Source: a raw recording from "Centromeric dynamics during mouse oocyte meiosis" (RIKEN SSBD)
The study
The project collects confocal time-lapses of mouse oocytes on SUMO, PIAS ligases, Sgo2 and PP2A at centromeres, and on centromeric cohesion. Nobody chose this recording for what it shows, so it may be uneventful.

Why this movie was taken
It is one of a set with a dominant-negative PIAS tethered to kinetochores through a Rec8 fragment that is, by its name, cleavable (Rec8f, here) or non-cleavable (Rec8f(nc), other movies). This oocyte expresses mNeonGreen-PIAS(dn)-Rec8f-CENP-C; the file name mentions only rec8f and cenpc. Left panel: green is mNeonGreen on the fusion, magenta is H2B-mCherry (chromosomes), in a maximum projection of 10 planes 2.6 µm apart, so depth is lost. Right panel: transmitted light, middle plane only; nothing in it is labelled. 0.119 µm per pixel, field 30 µm. 147 frames, about 6.02 min apart, 0 to 879 min; the stage at the first frame is not recorded. Smoothed, gamma 0.8, one fixed contrast per channel, so a weak channel may show mostly background; bleaching is uncorrected. Jumps of the whole field are probably microscope re-centring.
Question the movie was meant to answer (inferred from the design): where is the tethered fusion over time, and how do the chromosomes behave in an oocyte expressing it?

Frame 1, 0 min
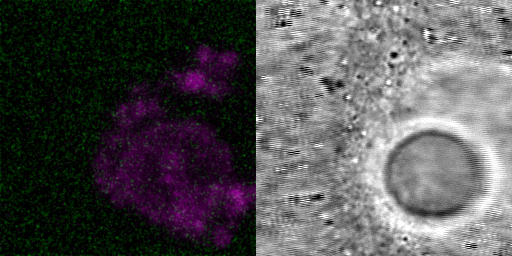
This is a fully grown mouse oocyte still in prophase I, with its nucleus, the germinal vesicle, apparently intact: in transmitted light the large, round, compact nucleolus sits in smooth nucleoplasm free of the granules that fill the neighbouring cytoplasm. H2B-mCherry shows chromatin wrapped around the nucleolus, with brighter clumps at its edge and a separate group farther out in the nucleoplasm. Such perinucleolar chromatin is typical of oocytes competent to resume meiosis, though individual bivalents cannot yet be told apart.

Normally, Cdk1 activation dissolves the envelope, the chromosomes condense, and a spindle gathers the bivalents. At anaphase I, separase cleaves Rec8 cohesin along the arms so homologues part, while Sgo2-PP2A protects centromeric Rec8 and keeps sister chromatids together until meiosis II.

Here CENP-C should carry the dominant-negative PIAS to centromeres, presumably blocking SUMO ligation there. The Rec8 linker should let separase cut the PIAS off its anchor. By the order of the name, mNeonGreen sits on the PIAS side, so a cut should remove the signal from centromeres.

For now mNeonGreen gives only a dim, grainy haze, weaker over the nucleus than over the cytoplasm, with no centromeric foci. A dilute pool of fusion may already be made and kept out of the nucleus, although cytoplasmic autofluorescence could look the same.

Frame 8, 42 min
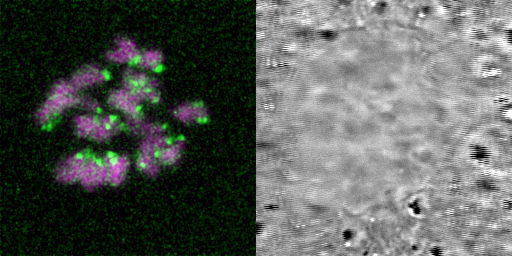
The oocyte has resumed meiosis, undergoing germinal vesicle breakdown. Between 6 and 12 min the nucleolus lost its sharp outline while the H2B ring around it contracted, so it was disassembling rather than just leaving focus. By 24 min chromatin had compacted, with at most a small round remnant, possibly nucleolar, left until 30 min. Cdk1 presumably drives both nuclear disassembly and condensation. By 42 min separate bivalents or small groups stand out in a granule-poor zone; no aligned plate has formed.

The difference in mNeonGreen haze between cytoplasm and nucleus has nearly levelled by 12 min, as expected once the envelope leaks. Centromeric fusion then appears between 12 and 18 min, first as clustered patches, then as brighter, discrete foci at chromosome ends and edges, as expected for telocentric mouse chromosomes. The patches probably resolve as joined chromocentres separate. A cytoplasmic pool that gains access to centromeres at breakdown would explain this order, although Cdk1 may also strengthen CENP-C binding. Persisting foci fit an uncut linker, as expected before separase activation.

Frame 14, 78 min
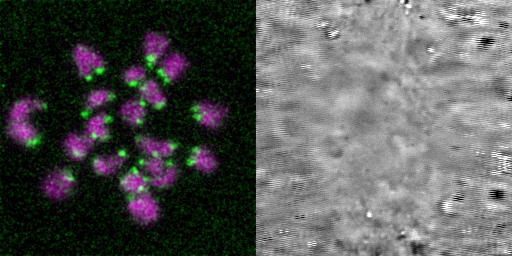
The oocyte is now in early prometaphase I: its bivalents separate from one another and spread outward, mostly between 54 and 72 min. By 78 min about 18 H2B bodies can be told apart, near the expected 20 bivalents. Most outlying bivalents point their fusion-marked centromeres toward the middle, arms outward. One long bivalent bends into a C with a focus at each end, as expected for homologues joined by a chiasma far from both centromeres, and both ends turn inward.

This fits a ball of microtubules growing among the chromosomes, with motors such as kinesin-10 pushing arms out while centromeres stay near the microtubules; in other mouse oocytes this precedes a ring-like prometaphase belt. Microtubules are unlabelled here, so this is inference.

The thin boundary of the former nucleus, visible to about 54 min, fades by 66 min, probably as envelope remnants disperse. The foci persist, so the linker still appears intact, and the tethered PIAS(dn) has not prevented individualization.

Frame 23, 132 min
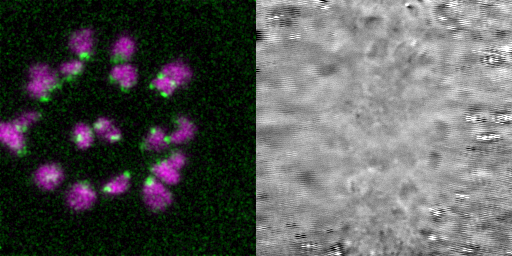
The oocyte is gathering its bivalents into a ring, the arrangement that the microtubule-ball model anticipated for prometaphase I. The chromosome group does not widen overall: inner bivalents move outward steadily, mainly after 96 min, while the outermost ones stay put or draw in, so by 132 min most share a rim around a nearly empty middle. In other mouse oocytes a prometaphase belt forms like this, as arm-pushing motors carry bivalents to the surface of the growing spindle. Two small bivalents remain centrally and could lie above or below the ring, since depth is lost; a shell seen in projection is also possible.

Many rim bivalents still hold their centromeres inward with arms outward, but one near the bottom lies along the rim with a fusion focus at each end. Biorientation cannot be judged. The foci persist, consistent with an uncut linker, and the tethered PIAS(dn) has not blocked this congression toward a belt.

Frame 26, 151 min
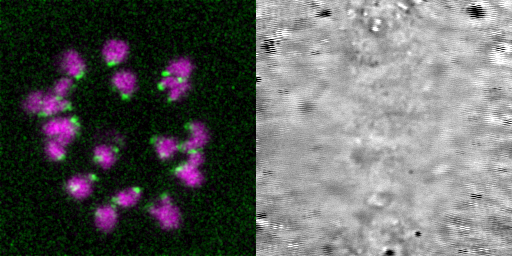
The oocyte stays in prometaphase I and still rearranges its bivalents around a microtubule mass that is presumably still growing, with no metaphase plate forming. The new evidence concerns depth: one of the two central bivalents dims by 144 min and is nearly gone at 151 min, along with its fusion foci. A whole bivalent is unlikely to vanish, so it probably moved out of the imaged planes. That places it near the top or bottom of the assembly and favours the shell seen in projection over the flat ring I leaned toward at 132 min.

The left-hand bivalents move toward the others, narrowing the group slightly, whereas top and bottom shift in opposite directions, suggesting a slight turn of the whole assembly beyond field drift.

Most centromeres still point inward, and the bivalent near the bottom keeps a focus at each end. Opposed foci alone do not prove biorientation. Persistent fusion foci still fit an uncut linker.

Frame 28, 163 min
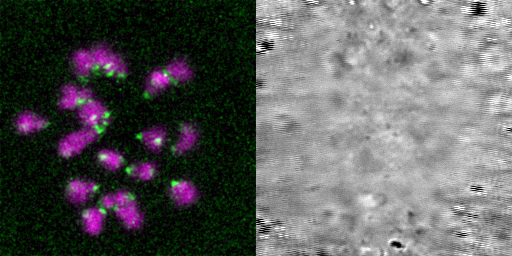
The oocyte is still in prometaphase I, and its bivalents are now moving individually rather than settling into a plate. The clearest case is a bivalent on the right rim that travels roughly 3 to 4 µm inward after 157 min, with a fusion focus at its leading end and its chromatin trailing. This suggests a centromere-led pull by dynein or a kinetochore-bound microtubule, although sliding over a spindle surface above or below the middle would look the same. Left-side bivalents also move inward, their centromeres crowding at the group's inner edge, while one outer bivalent is left isolated with its focus still facing the others. Two bivalents at the top draw together.

The middle is therefore no longer empty, so reading a belt at 132 min was premature. A remodelling shell seen in projection fits better.

The central bivalent keeps separated foci, but biorientation cannot be judged without microtubules. No homologue separation is evident, and the persistent foci still fit an uncut linker.

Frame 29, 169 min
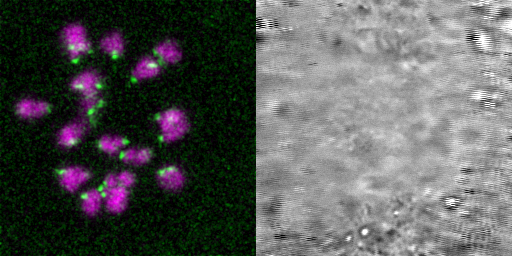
The oocyte remains in prometaphase I, and its bivalents are reversing and reorienting within one frame, as expected if kinetochore attachments are still transient. The two drawn together at the top are now about 4 µm apart, so that approach was not lasting. On the right, the bivalent that had travelled inward is gone from its central position and a single rounder body with two fusion foci sits near the rim. It probably swung back and overlaps its neighbour there, though one of the pair may have left the imaged planes. This weakens a sustained centromere-led pull and fits searching or sliding over a microtubule surface.

On the left, one bivalent's chromatin fades while its foci stay visible but smeared, consistent with tilt or movement in depth. The bottom-left bivalent, whose clearest focus faced inward, now shows it at the outer end, implying rotation. The two central bivalents lie nearly parallel, each with foci toward its ends, perhaps under opposing pulls, but biorientation remains unproven. No plate or homologue separation is evident, and the fusion persists at centromeres.

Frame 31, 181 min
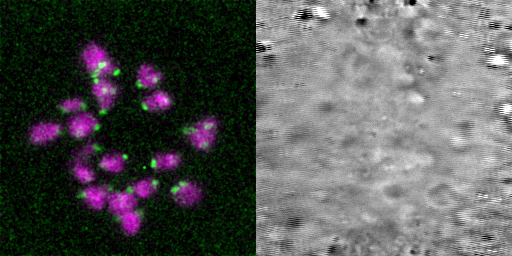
The oocyte is still in prometaphase I, and its bivalents are opening back out around the middle. The two central bivalents line up almost end to end at 175 min, then move apart; by 181 min their centres are about 6 µm apart, roughly twice the earlier gap. Their brightest fusion foci now face each other. Homologues parting at anaphase would normally lead with their centromeres, so this looks like two whole bivalents moving outward, arms first, probably by chromokinesin pushing or sliding over the microtubule mass. The parallel alignment that hinted at opposing pulls at 169 min was therefore short-lived.

The right rim bivalent also moves outward, widening the group slightly. At upper left, an elongated chromatin body with several foci, seen only at 175 min, may be overlapping bivalents rather than one stretched bivalent.

The open middle restores a ring-like projection, so a belt is again plausible, though a shell is not excluded. Centromeric foci persist, and no plate has formed.

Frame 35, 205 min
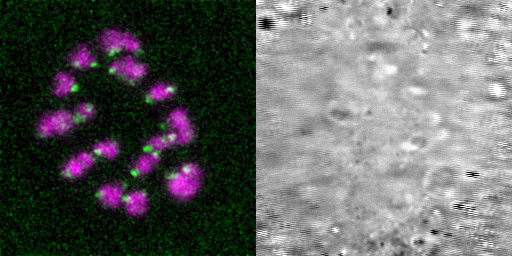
The oocyte is still in prometaphase I, but some of its bivalents are now turning parallel to one another, which may mark the start of spindle bipolarity. By 199 to 205 min, the upper-right bivalent and one at the lower right of the open middle, along with the slender body between them, lie at similar slants with fusion foci toward both ends. The lower-left bodies share that slant. A common axis is what opposing pulls on homologous centromeres would give, so this is better evidence for it than the brief alignment of two bivalents at 169 min, though shear along a microtubule mass could also align them.

Conversion is partial: bivalents at the top and upper left still point centromeres inward, the middle stays open, and no plate has formed. The large, bright body at lower right, new at 199 min, is probably two overlapping bivalents. The foci persist, so the linker still appears uncut, and the tethered PIAS(dn) has not prevented this reorientation.

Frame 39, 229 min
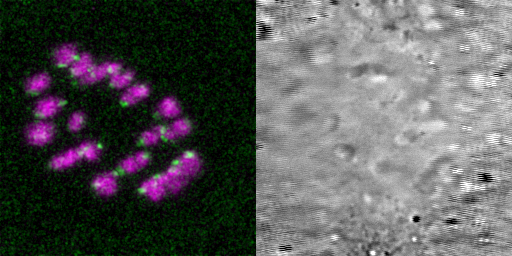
The oocyte is still in prometaphase I, but its bivalents now hold a common axis, which strengthens the case at 205 min for emerging bipolarity. The upper-right bivalent and the one at the lower right of the open middle keep that slant for the full 24 min, with fusion foci toward both ends, far longer than earlier alignments. Sustained opposing pulls on homologous centromeres would do this, although lateral binding to parallel microtubules could too.

Between them, several bivalents crowd together at 217 to 223 min, then one moves back to the rim, so not all are settled. The large lower-right body resolves into several lobes before becoming a long row with multiple foci, supporting overlapping bivalents. The group also lengthens modestly across the shared axis, as a developing equator might, but the middle stays open and several left-hand bivalents show no clear alignment. Foci persist, so the linker still appears uncut.

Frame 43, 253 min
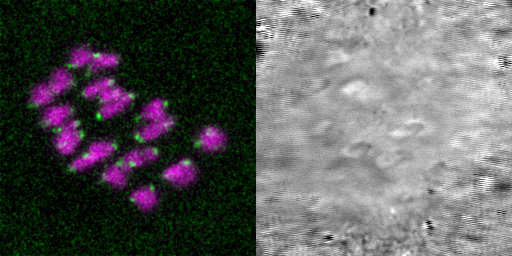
Most of the oocyte's bivalents are now turning onto the shared axis, stronger evidence that a bipolar spindle is pulling homologous centromeres apart. The small left-hand bivalent, without clear foci at 229 min, lies along this axis by 235 to 241 min with fusion at both ends, then joins its left neighbour. The bivalents in the upper-right row also show paired foci. Lateral microtubule binding could align arms, but persistent outward-facing foci favour biorientation in many bivalents, though tension is not measured.

The lower-left body lengthens to about 8 µm at 247 min, then shortens. This could be transient stretching, but foci along its middle suggest overlapping bivalents.

The left and upper-right rows draw closer, narrowing the gap, as would a belt viewed obliquely while bivalents congress. The plate remains incomplete: the large lower-right body splits into separate bivalents, and one moves outward with its clearest focus facing the group. No homologues separate, and the foci remain, consistent with an uncut linker.

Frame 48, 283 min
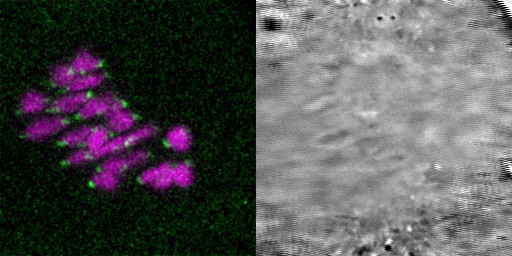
The oocyte is converting its belt into a broad, still disordered metaphase-like band, as expected when a bipolar spindle captures most bivalents. At 259 min the first bivalents bridge the open middle in two end-to-end rows, with fusion foci at their junctions. The two sides then interdigitate, mostly by 271 to 277 min, and at 283 min little of the gap remains. Many bivalents are now slender and parallel, with foci at their outer ends across the band, as opposing pulls on homologous centromeres would produce. A belt tilting edge-on would also close the gap in projection, so congression and rotation may both contribute.

The longest body at 283 min, nearly 12 µm, has foci along its middle and is probably overlapping bivalents, not one stretched pair.

Alignment remains incomplete: the isolated right-hand bivalent approaches the band only by 283 min, still rounded with its clearest focus inward, while two compact bivalents at the lower right come together. No anaphase is evident. The fusion foci still mark centromeres but have been dimming steadily, to about half their contrast at 126 min. Non-cleavable oocytes dim gradually over a comparable period, so bleaching or turnover is likelier than early cutting.

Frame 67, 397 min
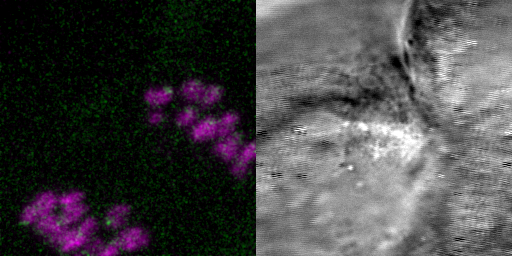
The oocyte has gone through anaphase I, which began between 385 and 391 min. From 301 min it held a metaphase-like band, with bivalents slanting along a shared axis. One outlying bivalent still stood 3 to 4 µm off at 355 min, reached the band by 373 min and was part of it at 385 min. At 391 min the band widens along the slant, fusion foci leading at its outer edges while chromatin still bridges the middle. By 397 min two chromosome sets lie about 19 µm apart along that axis, confirming the bipolarity inferred earlier.

Anaphase therefore waited until the last bivalent had joined. That fits a checkpoint satisfied on its arrival, although in mouse oocytes the checkpoint responds only weakly to a few misaligned chromosomes (PMC3898714).

Separase presumably cut arm Rec8, since chiasmata must resolve for homologues to part. The already faint foci dip further but remain in both sets, so a complete release of mNeonGreen-PIAS(dn) is not seen. A non-cleavable oocyte dips similarly at anaphase, so the dip alone cannot report linker cleavage.

A new cleft in transmitted light near the upper set is probably polar body furrowing. The tethered PIAS(dn) did not prevent homologue separation; sister cohesion cannot be judged yet.

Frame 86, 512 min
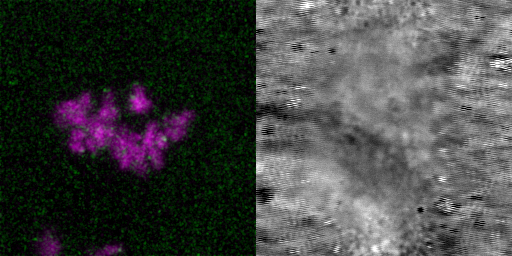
The oocyte has probably left telophase I and entered prometaphase II, keeping its chromatin condensed. From 409 min only one chromosome set is in view for over an hour; the other has left the field or imaged depth. This set gathers into a rounded cluster by 415 min and a compact mass about 10 µm across at 433 to 458 min, as expected when the anaphase spindle stops spreading chromosomes. Individual bodies detach by 476 min and scatter most widely near 488 min, then regroup into an irregular band by 512 min. Renewed Cdk1 activity and meiosis II spindle assembly probably drive this, though a polar body set could behave similarly.

The outlying bodies could be sister pairs or prematurely separated single chromatids; they cannot be distinguished here. Two bodies below the band may be stragglers or part of the other set.

Fusion foci stay clear on the clustered chromosomes from 415 to about 464 min, at least as strong as just before anaphase, then fade close to background as the bodies scatter. Much of the fusion therefore seems to have outlasted the separase pulse, perhaps uncut, although stacking of chromosomes in a compact mass may exaggerate the signal.

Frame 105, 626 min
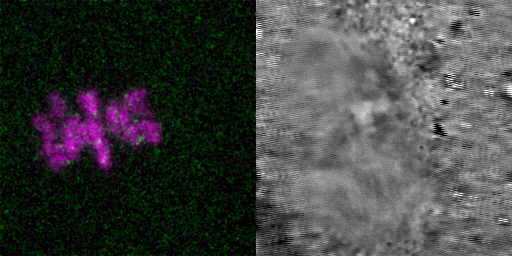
The oocyte repeats the prometaphase sequence in meiosis II, turning a scattered chromosome array into a metaphase II-like band. At 530 to 548 min about 18 to 20 separate H2B bodies form a rosette about 14 µm across, many with their fusion foci facing inward. That count fits 20 sister pairs better than 40 single chromatids, so cohesion between most sisters probably survived anaphase I despite the tethered PIAS(dn), although overlap could hide some singles.

Bodies gather from 566 min, and a band about 15 µm wide is established by 590 min and persists. Smooth, granule-poor cytoplasm on both sides of it fits a meiosis II spindle. Because the rosette and band are similarly wide, rotation of a plate may contribute alongside congression.

The second, dimmer, partly thread-like set, briefly visible at 530 min, is probably in the polar body, so the lower bodies at 512 min were more likely part of it than stragglers.

Foci sharpen at 530 to 548 min, then become faint. Surviving uncut fusion or new synthesis after separase shuts down could supply them.

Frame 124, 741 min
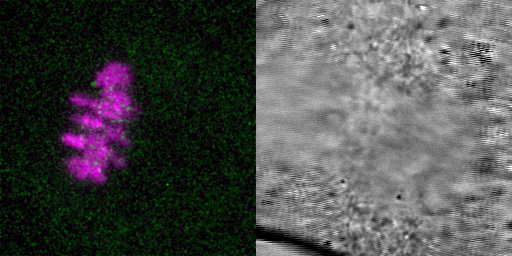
The oocyte is holding a metaphase II-like state while its whole spindle appears to turn. The chromosome band stays about 14 µm long but swings by roughly 60°, mostly after 662 min, and the granule-poor zones on its two flanks turn with it, so the chromosomes are not simply reshuffling. The nearby cell edge also changes slope, by perhaps 40°, so whole-oocyte rotation, or movement of the spindle with its patch of cortex, may account for much of the swing. Actin-driven flow or spindle repositioning could add the rest.

At 662 min one half of the band broadens around a dim centre, then narrows by 686 min, as a plate tilting in depth would. From 704 min several slender bodies lie across the band, consistent with tension along the spindle axis, though sister pairs and single chromatids cannot be told apart.

No set separates, as expected if Emi2 maintains the usual metaphase II arrest, so there is no sign yet of widespread sister separation. Fusion signal remains faint and patchy, close to background, and cannot report linker cleavage now.

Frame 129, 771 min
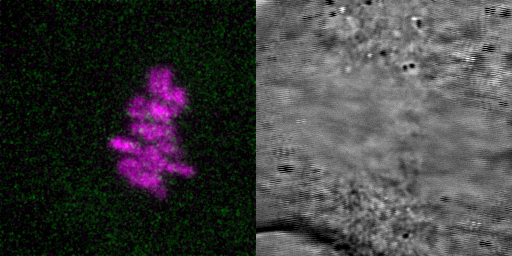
The oocyte keeps its chromosomes in a metaphase II-like band, but individual bodies still move along the presumed spindle axis, so alignment is dynamic. Around 753 min a body swings out from the upper flank with a faint fusion focus at its tip, then is back against the band by 759 min. A centromere-led poleward pull followed by recapture would explain this. Another body, at the lower flank, extends progressively from 759 to 771 min, while one on the opposite side keeps projecting. These could be sister pairs with unbalanced attachments or single chromatids that lost cohesion early; overlap prevents a count.

At 765 min bodies form two side-by-side columns with a narrow dim gap, briefly resembling sister separation, but the gap closes by 771 min and no sets part. Stretched pairs or tilt are likelier than anaphase II, so the arrest appears to hold.

The band turns less than 10° further, so the earlier swing has nearly ended. Fusion signal remains too sparse to report linker cleavage.

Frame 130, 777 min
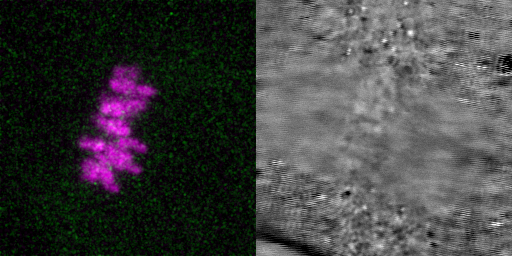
The oocyte remains in its metaphase II-like state, with single chromosome bodies still shifting along the presumed spindle axis rather than committing to anaphase. The body that had been extending from the lower flank since 759 min now reaches roughly 2 µm less far from the band, so that excursion was temporary. Kinetochore microtubules probably drew it out and then let it return, although tilt in depth would also shorten it. Two other bodies on the same flank now stand out as slender rods, while the one on the opposite flank keeps projecting.

Most bodies lie roughly parallel across the band with narrow gaps between them, consistent with sister pairs under tension, but overlap still hides any single chromatids. The band, the clear zones beside it and the cell edge move together by about 4 µm, so this is field or oocyte movement rather than spindle migration. The earlier turning has nearly stopped. Specks of fusion signal do not persist at chromosome tips and cannot be read as centromeres.

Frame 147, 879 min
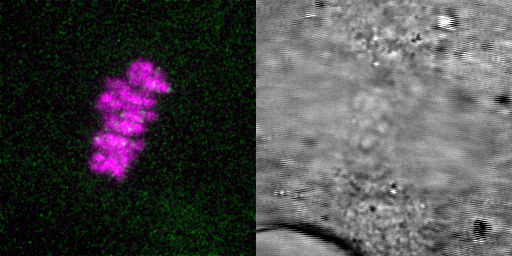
The oocyte remains in its metaphase II-like arrest to the end of the recording, with its chromosomes drawing closer to the plate and then loosening slightly. The rods projecting from both flanks at 777 min are largely drawn in by 843 min, and the band narrows from about 7 to 6 µm by 849 min, crossed by narrow gaps, as expected when kinetochore pulls on sister pairs balance. It is back to about 7 µm by 855 min and remains near that width at the end, so the tightening does not last. Single bodies still make excursions: one on the lower flank at 813 min, a rounded one from the middle of that flank at 819 min that is gone by 825 min, a dim thin one on the opposite flank at 861 min, and one at the upper end at 879 min with a faint fusion speck at its tip. The split at the upper end at 831 min closes by 837 min, so it was not anaphase II.

The band tilts back and forth without continuing its long swing, and granule-poor zones still flank it. With no set parting for nearly 290 min after 590 min, the arrest is probably Emi2-dependent. Early loss of cohesion in a few sister pairs cannot be excluded. The sparse fusion specks still cannot report linker cleavage.

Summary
The oocyte resumed meiosis and completed the first division. The nucleolus and nucleus broke down from about 6 to 24 min, presumably under Cdk1, and chromatin condensed into about 18 visible bodies by 78 min, near the expected 20 bivalents. They spread around a presumed microtubule mass, mostly with centromeres inward. Bivalents moved and turned individually until about 181 min, then took up a common axis from 199 to 253 min, as opposing pulls on homologous centromeres would produce. A broad, imperfect metaphase-like band formed by 283 min, and the last outlying bivalent reached it by 373 min. Anaphase I began between 385 and 391 min, presumably after separase cut arm Rec8, and the sets were about 19 µm apart by 397 min.

The set that stayed in view compacted, scattered widely by 488 min and formed a rosette of about 20 bodies at 530 to 548 min, more consistent with sister pairs than with 40 single chromatids. From 590 min to the end it held a turning, metaphase II-like band, with no second anaphase, as expected of Emi2-dependent arrest.

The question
Partly. The fusion appeared at centromeres between 12 and 18 min and marked chromosome ends through meiosis I. Its foci dimmed steadily from about 130 min, to roughly a quarter of their peak contrast by 379 min, before anaphase. They dipped a little more at 391 to 403 min but were not lost: they were clear again from 415 to 464 min, faded as chromosomes scattered, and were weakly visible at 530 to 548 min. By 626 and 879 min the signal is too weak to localise reliably. A non-cleavable oocyte shows the same gradual dimming, small anaphase dip and foci after anaphase, so this recording gives no clear evidence that separase released mNeonGreen-PIAS(dn). Bleaching, depth and partial cleavage remain possible. Chromosomes individualised, apparently bioriented and separated as homologues, then aligned again. Whether the fusion caused subtle defects cannot be judged from one oocyte without control oocytes lacking it.

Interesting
1. Anaphase began 12 to 18 min after the last outlying bivalent was first seen touching the band. The checkpoint may have been satisfied by its arrival; equally, it responds only weakly to a few misaligned chromosomes in mouse oocytes (PMC3898714), or PIAS(dn) may weaken it. The timing is fairly sure, the cause unknown. Compare timing and Mad2 with control and non-cleavable oocytes, and add a checkpoint inhibitor.

2. Fusion foci outlasted anaphase I. The linker may be cut poorly at centromeres, perhaps protected by Sgo2-PP2A, or new protein may bind after separase shuts down. Persistence to about 464 min is fairly sure, the cause is not, and crowding in the compact mass may exaggerate the signal. Image deeper stacks, block translation after anaphase I, photobleach the early pool, or add a second tag on the CENP-C side to read cutting directly.

3. The metaphase II-like band swung by roughly 60° between 626 and 741 min, with its clear zones, then nearly stopped. The turn is likely real, but the nearby cell edge also changed slope, so whole-oocyte rotation may contribute much of it. Actin flow or spindle anchoring could drive the rest. Label microtubules and cortex, and inhibit Arp2/3. Single bodies also projected temporarily; centromere labels and chromatid counts would test early sister separation.

